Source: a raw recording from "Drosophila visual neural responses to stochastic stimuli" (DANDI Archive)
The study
The authors image neurons of the motion-detection circuit in the optic lobe of living fruit flies by two-photon microscopy while the flies view visual stimuli. They alter ion channel expression in single cell types to ask how the timing of inputs to the direction-selective T4 and T5 cells sets the speed tuning of motion detection.

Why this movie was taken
It is one of many recordings and was not chosen for what it shows, so it may be uneventful. This is a control female with no manipulation listed; other flies in the set overexpress the potassium channel slowpoke in Mi1. Mi1 neurons, excitatory medulla inputs to T4, carry GCaMP6f (brighter when calcium rises; 930 nm excitation). One grey fluorescence panel. The clip is an excerpt (raw frames 4345-5124 of 11576), 4 raw frames averaged per movie frame, 195 frames over 0 to 59.69 s, about 0.31 s apart. Times assume the stated 13 Hz; the series header says 3 Hz, taken to be an error. Averaging hides faster changes. Lightly smoothed, fixed contrast, enlarged 2x; may be rotated or mirrored. Stored frames appear already motion-corrected, so black margins and jumps can occur; bleaching is uncorrected. Stripes or uniform flicker are probably stray stimulus light. Stimulus identity and timing in this clip are not stored. Scale not recorded.

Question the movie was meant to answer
How does calcium in control Mi1 neurons vary over time during a visual stimulus session, for comparison with flies whose Mi1 ion channel expression is altered?

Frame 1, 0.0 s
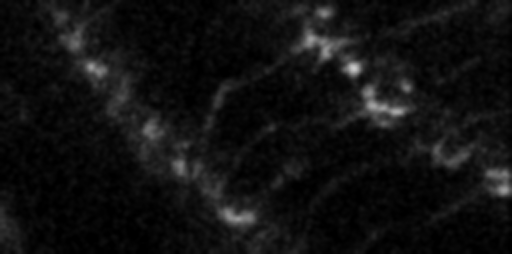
These are Mi1 neurons, columnar cells of the medulla, with roughly one per column, each sampling one point of visual space. From other work, a brightness increment quiets L1, whose glutamate inhibits Mi1 mainly through GluClα, although Mi1's ON response also needs GABAergic inhibition elsewhere in the circuit and survives loss of GluClα in single cell types [PMC6845231]. "L1 inhibition" is therefore shorthand for this network. Mi1 depolarises, calcium enters, and its terminals release acetylcholine onto T4 dendrites in layer M10, supplying about a third of T4's input synapses [PMC5435463]. T4 compares this input with differently timed inputs from neighbouring columns, so the speed of Mi1's rise and decay helps set which motion speeds T4 prefers. Slowpoke, a calcium-activated potassium channel, could alter that timing; this control fly supplies the normal reference.

Mi1 arbors form two layered bands here, each a row of separate column-sized tufts, joined by thin neurites that cross the dark neuropil between them. Because neurites continue beyond the band with cup-shaped arbors but not obviously past the other, I would guess that the cupped band is M5, a dendritic layer, and the other M9/10, where Mi1 contacts T4. No cell bodies are evident.

GCaMP6f signal is strongest in compact arbor patches and weak in the neurites, which fits larger membrane volume and possibly more calcium at synaptic sites. Differences between columns could equally reflect expression or focus, so one frame cannot distinguish rest from a visual response.

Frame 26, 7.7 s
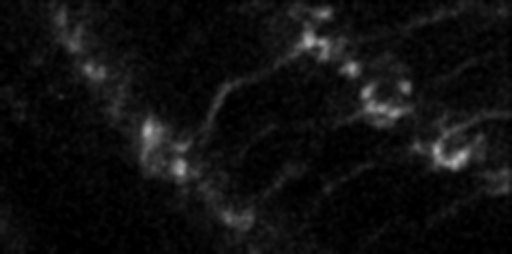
Individual Mi1 columns are raising and lowering calcium at different times. The two upper arbors of the presumed M5 band dim by 2.5 s, stay low and then recover in one step at 7.4 s. The next cupped arbor does nearly the opposite, faint at 1.2 s, about three times brighter near 6 s and still raised now, while its neighbour at the field edge declines after 2.5 s. Outlines persist and adjacent columns diverge, so these are probably real calcium changes.

Neurites brighten with their arbors: the cupped cell's outward process appears as it rises, and the uppermost arbor's link to the deeper band is clear again at 7.7 s, where it approaches two bright tufts. Calcium therefore seems to rise along much of a cell, as expected if graded depolarisation spreads through it. Most of the presumed M9/10 band peaks around 5.2 s and then fades; after a brief dip at 7.1 s that spans all columns, only those two tufts come back strongly. Each column is probably following local contrast, with some faster change common to all, giving T4 a spatially patterned input.

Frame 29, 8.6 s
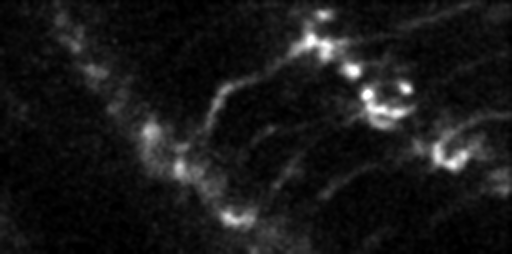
Several neighbouring Mi1 columns now raise calcium together, where earlier they diverged. The uppermost arbors, the compact arbor beside them and the next cupped arbor in the presumed M5 band brighten sharply by 8.3 s and are brighter still at 8.6 s, roughly doubling since 7.7 s. The cupped arbor nearer the field edge also rises by 8.3 s, then levels off. A brightness increase spanning these columns would probably release their Mi1 cells from L1 inhibition together.

The uppermost cell's neurite more than doubles with its arbor, again suggesting that calcium rises along the cell. In the presumed M9/10 band, the lowest tuft climbs to its strongest level so far. The two previously active tufts lose more than a third of their signal at 8.0 s, when the M5 arbors are steady or rising, and then overtake their earlier level by 8.6 s, while the upper stretch stays weak. This unevenness argues against a uniform change in illumination. T4 dendrites are therefore probably receiving stronger acetylcholine input from only some columns.

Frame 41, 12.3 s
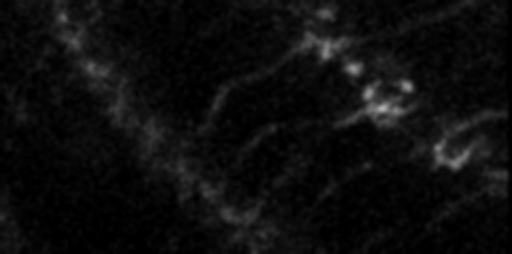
Mi1 columns share one strong pulse, diverge, and then lose calcium together. At 9.5 s nearly every arbor in both presumed layers peaks at once, the lowest deep tuft almost doubling within 0.3 s, and the central deep tufts have lost about half of it by 9.8 to 10.2 s. The large cupped arbor stays high from 8.6 to 11.7 s, although display saturation hides some modulation at the peak. The uppermost arbors sag by 10.2 s and recover by 11.1 s, while the cup nearer the field edge weakens until 10.8 s, then partly recovers by 11.7 s. In the deep band, the two central tufts fade and the upper stretch brightens by 11.7 s.

Between 11.7 and 12.3 s all columns drop, most of them roughly halving in the last 0.3 s, the edge cup included. Darkening across these columns would probably depolarise L1, whose glutamate inhibits Mi1, closing calcium entry and reducing acetylcholine release onto T4. The neurites dim proportionally less than the arbors, which argues against a uniform loss of signal; a small lateral tissue movement, suggested by the dark margin, may contribute.

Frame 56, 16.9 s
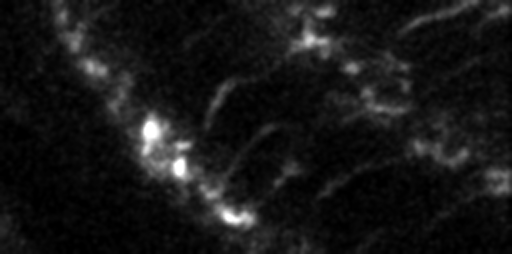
Mi1 calcium sinks to a shared low, then rebounds strongly in part of the presumed M9/10 band. The uppermost M5 arbors and large cup recover briefly at 12.6 to 12.9 s, fade through 14.8 s and are faint at 16.0 s, while the deep band rises modestly by 15.4 s before dimming too. The two tufts near the uppermost cell's neurite brighten about fourfold in one 0.3 s step at 16.6 s, before that neurite has risen, and are brighter still at 16.9 s. The lowest tuft climbs as steeply, the uppermost arbors and their neurite follow by 16.9 s, and the large cup recovers only partly. A local brightness increase relieving L1 inhibition could produce this, strengthening acetylcholine input to T4 in those columns.

The edge cup loses its outward neurite because the whole cell falls silent: arbor and neurite fade together from 13.5 to 16.0 s. The rebounding tufts have the same internal pattern as in their earlier active periods and the rise is confined to particular columns, so calcium explains it better than a change of focus, although a small axial shift cannot be excluded. The tufts' lead over the nearest neurite suggests that they belong partly to another column.

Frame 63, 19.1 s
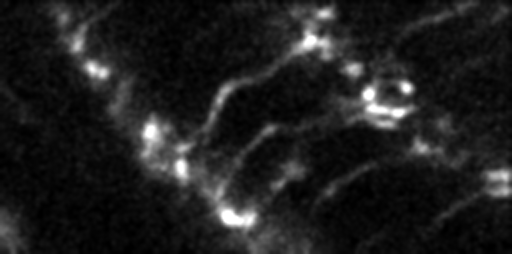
Mi1 calcium rises and falls twice, and the two waves favour different columns. After a shared dip at 17.2 s, the uppermost M5 arbors, the two central deep tufts and the lowest deep tuft climb to a peak at 17.8 s, while the large cup rises only moderately. Most of these are lower by 18.5 s, yet the arbor at the far field edge stays bright, which argues against a uniform loss of signal. A diffuse patch beyond the deep band, of unknown identity, brightens with it. By 19.1 s the large cup is at its strongest of the interval, the upper deep band has brightened and the uppermost arbors have regained their peak, while the central tufts recover only partly and the edge cup stays silent. Local brightness changes reaching columns at different times could produce this, so T4 would receive acetylcholine in a shifting pattern.

The uppermost cell's neurite rises and falls with its arbor along an unchanged path, supporting calcium rising along that cell. A process arriving beside the lowest tuft rises and dips with that tuft, and at 17.8 s both are near their peak while the large cup, which the process appears to join, is not; the cup and tuft are therefore not clearly one cell. Beside the silent edge cup, a small knob and its deep-going process brighten, so they belong to a different cell from the edge cup.

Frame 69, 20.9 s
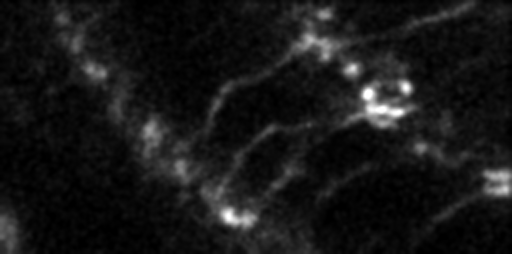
Calcium is falling in many Mi1 columns but is held high in a few. In the presumed M9/10 band, the upper stretch and two central tufts fade over about a second from 19.1 s, the tufts briefly recover at 20.6 s, and then fall to their lowest by 20.9 s. The uppermost M5 arbors decline more gently, while the large cup and far-edge arbor stay bright and the lowest deep tuft sags slowly, weakening clearly only at the end. The central tufts lose only 10 to 15% per 0.3 s step in the first decline, slower than the roughly one-half losses that GCaMP6f permits elsewhere, suggesting that excitation is being withdrawn gradually, perhaps as local brightness falls and L1 inhibition returns. T4 would then lose acetylcholine input mainly in those columns.

The outward neurite running toward the uppermost arbor is brightest in its outer part at 19.7 to 20.0 s, when that arbor has already declined, so the outer part may belong to the fainter arbor above the large cup. The large cup's neurite seems to meet two neighbouring processes, both leading to the lowest tuft and fading slowly with it, so which of them the cup owns cannot be settled.

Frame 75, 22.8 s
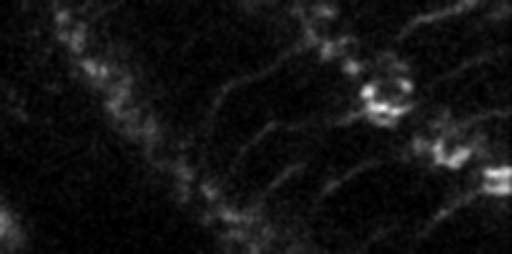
Mi1 calcium makes a brief shared rise and then drains from most columns, while one column moves the other way. At 21.5 s the upper deep tufts flare to about twice their level, and the lowest deep tuft, uppermost M5 arbors and large cup are bright. They then fall over about 1 s to a low near 22.5 s, and the central tufts fade to near silence. The far-edge arbor stays bright. The edge cup lifts at 21.5 s, sags, and then nearly doubles to its peak at 22.8 s. Probably darkening restores L1 inhibition over most of these columns while a local brightening relieves it near the edge cup, so acetylcholine drive to T4 would shift between columns.

By 22.8 s the large cup has stopped falling, but the uppermost arbors keep dimming and the lowest tuft does not recover. The edge cup's outward neurite reappears as its arbor rises, as expected if calcium rises along that cell. The outer part of the neurite beyond the uppermost arbor brightens at 22.8 s while that arbor fades, supporting my suspicion that it belongs to another cell.

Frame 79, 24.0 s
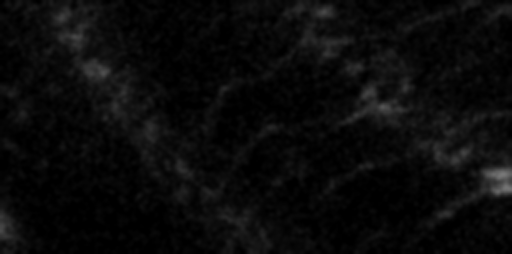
Calcium drains from almost all the visible Mi1 columns within about a second, ending the previous divergence between them. The uppermost M5 arbors are already weaker by 23.1 s and the large cup by 23.4 s, while the edge cup holds until then. All drop steeply by 23.7 s and are faint at 24.0 s, and the presumed M9/10 band fades over the same last two steps. Darkening across these columns probably restores L1's glutamatergic inhibition, so Mi1 repolarises and T4 loses acetylcholine input broadly. The steep phase is fast enough that GCaMP6f's own decay may limit it. The far-edge arbor dims last and least, and still keeps about half its signal at 24.0 s.

At 23.7 s both cups keep their outlines while dimming, which favours calcium loss. By 24.0 s the large cup's ring is barely above background and the uppermost cell's neurite, though still traceable, has dimmed with the rest, so no change of focus is needed to explain the last step. Because neurites stay traceable while their arbors nearly vanish, a neurite's visibility alone is weak evidence of calcium; its change in brightness is the better sign.

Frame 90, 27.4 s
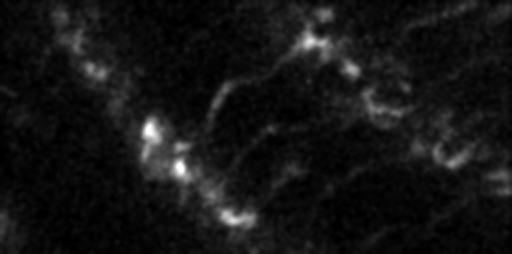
Mi1 columns stay in their shared low for almost 2 s, then raise calcium in two steps that favour different columns. At 26.2 s the upper stretch and central tufts of the presumed M9/10 band pulse for a single 0.3 s step, while the uppermost M5 arbors rise only slightly; the pulse has partly subsided by 26.5 s. By 27.1 s the uppermost arbors are climbing, and by 27.4 s the central tufts, lowest deep tuft and uppermost arbors brighten steeply, the large cup rises less, and the upper deep stretch remains below its earlier pulse. The far-edge arbor has mostly dimmed from its earlier high level. A local brightening probably releases these Mi1 cells from L1 inhibition, so T4 dendrites there receive a sudden rise in acetylcholine.

The uppermost cell's neurite, already continuous but dim at 26.8 s, more than doubles along the same path while the edge cup's does not. This supports calcium rising along that cell better than visibility alone did. The central tufts brighten with the same internal pattern as in earlier bouts, so the same structures are in the section. Much the same columns rebounded at 16.9 s, so a recurring stimulus is possible but unproven.

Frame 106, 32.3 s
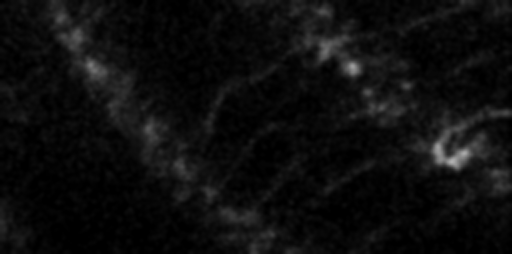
Most Mi1 columns pass through two calcium surges and then lose calcium, while the edge cup follows its own slower course and ends as the brightest cup. After a shared dip at 28.0 s, the uppermost M5 arbors, large cup and deep tufts recover by 28.9 s, but the edge cup stays weak and rises from 29.2 to 29.8 s, as the central deep tufts sink. A second shared dip at 30.2 s reverses within 0.3 s, and nearly all are high at 30.5 to 30.8 s, begin to decline by 31.4 s and are low by 32.3 s, the upper deep stretch less than the tufts below it. Darkening over most columns probably restores L1 inhibition, while the edge cup's column still sees relative brightness, so T4 keeps acetylcholine input mainly there.

The edge cup's outward neurite brightens with its arbor and stays comparatively bright through the collapse, as expected if calcium rises along that cell; the deep-going process from the knob beside it does not share this persistence. At 29.8 s the uppermost cell's neurite is still fairly bright while the nearby central tufts have faded, so those tufts may belong partly to other columns.

Even the edge cup joins the brief 30.2 s dip, so fast changes are shared across columns that otherwise behave differently.

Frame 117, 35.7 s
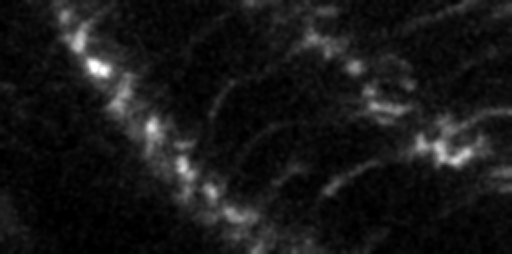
Mi1 columns partly regain calcium, lose it together, then surge most strongly in the presumed M9/10 terminals. The deep band climbs, with a setback, from 32.3 to 33.8 s while the uppermost M5 arbors drift down and the edge cup stays high. All fall by 34.5 s, this time including the edge cup and its outward neurite. The deep band and edge cup rebound by 34.8 s; the edge cup regains most of its earlier level, the uppermost arbors only their modest one, and the deep band climbs on to a peak at 35.7 s, especially its upper stretch and central tufts. A brief darkening followed by local brightening could restore, then relieve, L1 inhibition, so T4 would lose and regain acetylcholine within about a second.

The upper deep tufts probably belong to columns whose M5 arbors lie outside this section, so the layer difference need not be within single cells. The knob beside the edge cup and its deep-going process also surge at 35.7 s while the edge cup hardly changes; this second cell, overlapping the first, accounts for the cup's altered outline without a shift of focus.

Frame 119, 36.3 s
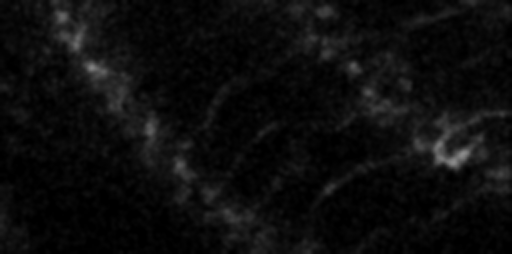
Mi1 columns lose most of the surge that peaked at 35.7 s, while the edge cup keeps more of its calcium. The presumed M9/10 tufts fall to about half by 36.0 s with their outlines largely intact, and lose about a third of the rest by 36.3 s; the uppermost M5 arbors and large cup fade alongside them. A drop this quick probably means excitation ended abruptly, with GCaMP6f's own decay limiting the visible rate. Renewed L1 inhibition on darkening would do this, making T4's acetylcholine pulse brief in most columns. The edge cup dims more slowly and remains the brightest cup, so its column may still see relative brightness, as at 32.3 s.

The knob beside the edge cup falls as steeply as the deep tufts, whereas its deep-going process dims less and so stands out. That process ends at the knob rather than in the edge cup. The tufts' blurred look at 36.3 s goes with their low signal and need not mean that focus changed.

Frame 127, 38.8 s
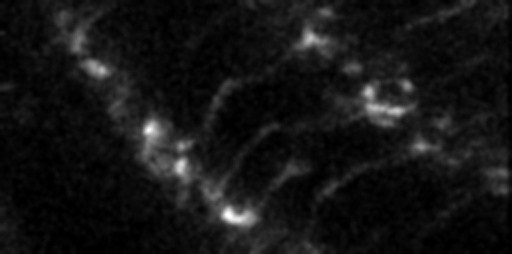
Mi1 columns trade places: the edge cup loses its calcium while most others rise from their shared low. The edge cup still brightens at 36.6 s, then it and its outward neurite fade to near background by 37.8 s. The presumed M9/10 tufts flicker up at 37.5 s and sink again. By 38.5 s the large cup, uppermost M5 arbors and lowest deep tuft brighten steeply, and the central deep tufts strengthen further by 38.8 s. Local brightening probably relieves L1 inhibition in these columns as darkening restores it at the edge cup, so T4's acetylcholine input shifts between columns. The knob beside the edge cup rises with this new group while the edge cup falls, confirming that the two are separate cells.

The large cup brightens along an outline already visible at 37.8 s, and its neurite brightens too, favouring calcium over focus. The neurite that enters the deep band beside the lowest tuft and the separate short process that points at the tuft rise in step with each other and with the tuft, so both appear to belong to whichever cell or cells form it; the large cup rises with them here.

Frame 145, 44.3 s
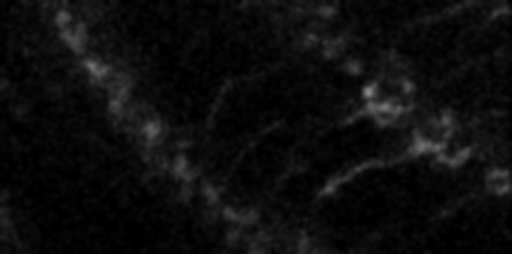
Mi1 columns fall out of step, then the longest-lasting signal collapses. The central tufts of the presumed M9/10 band lose calcium by 39.7 s and afterwards only flicker, while the large cup climbs to a peak at 40.3 s and stays high, with dips, through 43.7 s. The uppermost cell's arbors and neurite brighten together at 39.1 s and again at 40.3 s along an unchanged path, then fade by 42.5 s. The knob beside the edge cup and its deep-going process brighten from 39.4 s and hold a plateau from 41.5 to 44.0 s, while the edge cup itself stays nearly silent. Local brightness probably moves between columns, handing acetylcholine drive from one group of T4 inputs to another. The large cup's plateau could be prolonged excitation or repeated brightenings blurred by GCaMP6f decay.

By 44.3 s the large cup has dimmed steeply with its ring intact, favouring restored L1 inhibition over defocus; the knob cell falls less and its process stays comparatively bright.

The lowest tuft and the two processes leading to it fade during the large cup's plateau, so they do not follow the cup alone. The tuft may combine the cup's terminal with another cell's.

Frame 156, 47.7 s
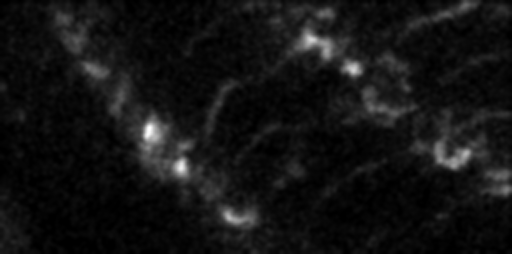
Mi1 columns finish draining to a shared low, then a subset reactivates in sequence. All visible arbors fade from 44.3 s, the knob cell last after a small rebound near 45.2 s, and are faint by 46.2 s, consistent with sustained L1 inhibition. The central tufts of the presumed M9/10 band begin rising by 46.5 s and reach four to five times their low level by 46.8 s, when the uppermost M5 arbors and edge cup are only starting to rise. The lowest deep tuft climbs by 47.7 s, and the uppermost cell's neurite brightens clearly only then. Local brightening probably reaches these columns at slightly different times, restoring acetylcholine drive to T4 in a staggered pattern.

The central tufts' lead of nearly a second over the neurite again suggests that they belong partly to other columns. The lowest tuft surges while the large cup stays weak, so the tuft is not driven by the cup's cell alone. The edge cup's rim and outward neurite brighten while the knob's deep-going process stays dim, the reverse of the previous interval, as expected of two separate cells.

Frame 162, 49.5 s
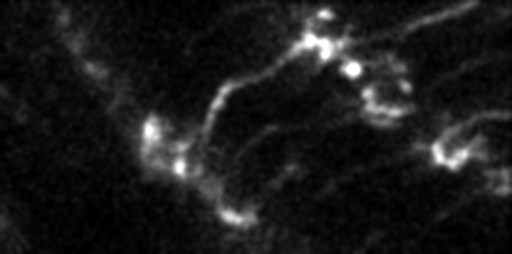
Mi1 columns lose part of the new calcium rise almost at once, then regain it, most strongly in the uppermost cell. Nearly all arbors dim at 48.0 s, the central deep tufts by about half; thin neurites remain traceable but do not brighten, so a calcium dip explains this better than refocusing. The edge cup recovers first, by 48.3 s. By 48.6 s the uppermost M5 arbors, their neurite and the central deep tufts have risen steeply. Local brightening probably relieves L1 inhibition there, and this drive is sustained: the uppermost cell stays high through 49.5 s, its neurite bright along an unchanged path, the best evidence yet for calcium rising along one cell.

The large cup stays weak until 49.2 s, then brightens at 49.5 s with its ring intact, as if excitation reaches its column nearly a second later; most other columns also gain a little at 49.5 s. The upper deep stretch stays weak, so T4's acetylcholine input stays patchy. The edge cup's outward neurite brightens strongly while the neighbouring knob's deep-going process stays dim, keeping those two cells apart.

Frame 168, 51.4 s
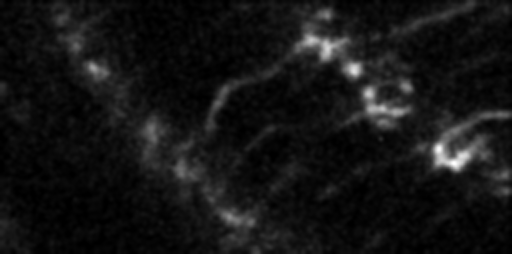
Mi1 columns give up their shared excitation in steps, while the edge cup and large cup keep most of their calcium. The central tufts of the presumed M9/10 band and the uppermost cell's arbors and neurite lose a fifth to a quarter by 49.8 s, sag slowly until 50.5 s, roughly hold to 51.1 s, then drop by 51.4 s, most steeply in the tufts. Excitation is probably waning gradually, then cut off as darkening restores L1 inhibition. The edge cup and its outward neurite dip slightly at 50.5 s but are bright again by 51.1 s, and one upper deep tuft stays raised, so T4's acetylcholine input shifts between columns rather than vanishing.

At 50.2 and 50.8 s the uppermost cell's neurite appears to meet a short branch of the central tufts, so at least part of them probably belongs to that cell. Yet in the last step the tufts lose nearly half their signal and the neurite about a fifth, so the tufts may still mix calcium from more than one column.

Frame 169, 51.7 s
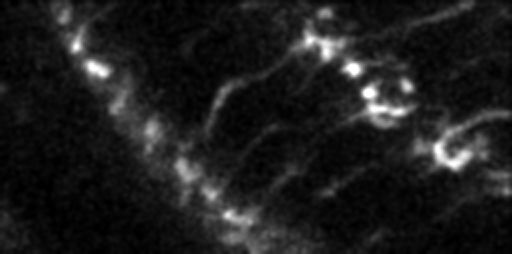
Mi1 columns regain calcium within a single 0.3 s step, most strongly in the upper stretch of the presumed M9/10 band. There, the tuft that stayed raised at 51.4 s and the one beyond it brighten two- to threefold, while the central and lowest tufts rise by about two thirds or more. In M5, the large cup and the compact arbor beside it brighten by roughly half. The knob beside the edge cup more than doubles, and its deep-going process rises too. The uppermost cell's arbors and neurite gain about a quarter, and the edge cup only slightly more than nothing. Every column moves in the same direction but by very different amounts. A brightening shared across the field, relieving L1 inhibition unevenly, could do this, restoring acetylcholine drive to T4 mainly in the upper columns, whose M5 arbors may lie outside this section.

The edge cup's outline changes because the knob cell lights up beside it, and the deep tufts keep their internal pattern, so most of the step is probably calcium. A small axial movement could still exaggerate so brief and general a rise.

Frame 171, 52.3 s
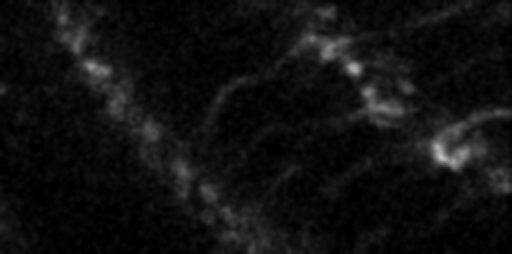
Mi1 columns lose the surge of 51.7 s within about 0.6 s, while the edge cup keeps the most calcium. At 52.0 s the presumed M9/10 tufts, most clearly the lowest, and the large cup have dimmed with outlines largely intact, which favours calcium loss. By 52.3 s the large cup, uppermost M5 arbors and the knob beside the edge cup fall steeply and the deep band sinks further, yet the edge cup and its outward neurite stay comparatively bright. Darkening probably restores L1 inhibition over most columns, making T4's acetylcholine pulse brief, while the edge cup's column may again see relative brightness.

The uppermost cell's neurite dims in proportion to its arbors along an unchanged path, as expected if calcium falls along the cell. The arbors' lost detail at 52.3 s goes with their low signal, although slight blur may exaggerate the final step. At 52.0 s this neurite nearly reaches the central tufts, supporting their partial assignment to that cell.

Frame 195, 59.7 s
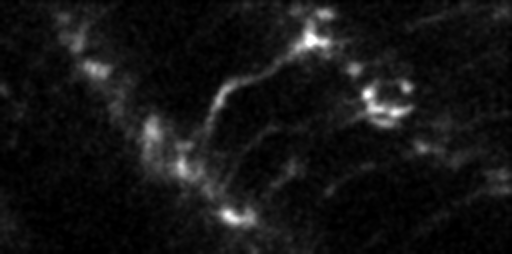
Mi1 columns reach a shared low and then reactivate, with the active group switching. After fading by 53.8 s, the presumed M9/10 band, edge cup and the knob beside it pulse for one 0.3 s step at 54.8 s, while the large cup and uppermost M5 arbors barely recover. The band falls back and pulses again at 55.7 s, when its upper stretch is strongest and outlasts the rest to 56.0 s; by 57.2 s even the edge cup and its outward neurite have faded. The uppermost arbors, large cup and central and lowest tufts then climb to 58.5 s, pause near 59.1 s and rise steeply at 59.7 s, while the edge cup stays silent. Local brightening probably relieves L1 inhibition in the first group only, redirecting acetylcholine drive to T4.

The uppermost cell's neurite brightens strongly along its unchanged path toward the central tufts, again favouring calcium rising along one cell. The large cup's ring reappears in its earlier pattern as it brightens. Its process now runs through the upper path to the band just beside the lowest tuft, which rises with it, so the cup may contribute to that tuft without accounting for all its activity. Without stimulus timing, these second-scale fluctuations cannot give Mi1's response latency.

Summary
Mi1 cells relay brightness increases from the lamina to T4. In other work, brightening quiets L1, relieving its glutamatergic inhibition, with GABAergic inhibition also needed [PMC6845231], so Mi1 depolarises and releases acetylcholine onto T4. Here GCaMP6f follows Mi1 calcium in two arbor bands, probably M5 and M9/10, and in the neurites between them.

Calcium fluctuated repeatedly over 0.3 s to several seconds, on two scales. Slow changes, over seconds, were specific to columns or small groups. Fast changes, within about a second, were largely shared: nearly every arbor peaked at 9.5 s, roughly halved at 12.3 s, dipped at 30.2 s and rose at 51.7 s. Further surges came near 17.8, 35.7, 49.5 and 59.7 s, with shared lows near 16.0, 24.0 and 46.2 s. The active group kept changing: the edge cup stayed the brightest cup at 32.3 s as most columns dimmed, but was weak at 19.1 and 59.7 s as the large cup and uppermost cell were bright. Changing local and wider brightness probably drove this, giving T4 patchy input, but the stimulus is unknown. Arbors mostly kept their internal pattern from one bright period to the next and silent neurites stayed nearly flat, so focus shifts are unlikely to be the main cause, although small ones cannot be excluded.

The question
The movie answers this partly. Control Mi1 calcium is irregular and column-specific over seconds, with a faster component common to the columns; two other control recordings, one from the same fly and one from another, show the same sign-matched fast changes. Signals rise within one or a few 0.3 s frames (16.6, 51.7 s). Their fastest falls leave about 0.4 to 0.5 of the signal after 0.3 s (12.3, 28.0, 36.0 s), close to what GCaMP6f decay may allow, while others are slower (20.0 s). The uppermost cell is bright at 19.1 and 59.7 s but dim at 32.3 s, when the edge cup is bright. Signals return late in the clip at similar strength in most columns, so bleaching has not abolished them.

It cannot give response latency, kernel or speed tuning: stimulus timing is missing, and averaging and GCaMP6f kinetics hide fast changes. Without a matched slowpoke fly and known stimulus, no manipulation effect can be judged.

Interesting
1. Columns that are unrelated over seconds still flicker together. The edge cup and the knob beside it are uncorrelated slowly (r about -0.1) but strongly correlated in their fast changes (r about 0.75). This could reflect full-field brightness changes superimposed on local ones, shared network inhibition, or small axial movement. I am sure of the pattern, unsure of its cause. Known full-field and local stimuli, with a second, calcium-independent fluorophore imaged volumetrically, would separate these.

2. The uppermost cell's M5 arbors and neurite brighten together along an unchanged path (49.5, 59.7 s; r about 0.96 over the clip), so calcium probably rises along much of the cell. I am fairly sure for this cell; its link to the central tufts is partial, since they led its neurite by nearly a second at 46.8 s. Sparse labelling with faster voltage and calcium imaging could show whether depolarisation spreads passively or calcium channels act locally.

3. The edge cup and its outward neurite form one cell (r about 0.96), and the knob beside it with the deep-going process forms another (r about 0.94): only the second was active at 41.5 to 44.0 s, and mainly the first at 32.3 and 49.5 s. I am confident these are two cells, not compartments of one. The lowest deep tuft is less clear: two processes track it closely, but the large cup does so only partly, so it may mix two cells. Single-cell labelling and a z-stack would resolve this.

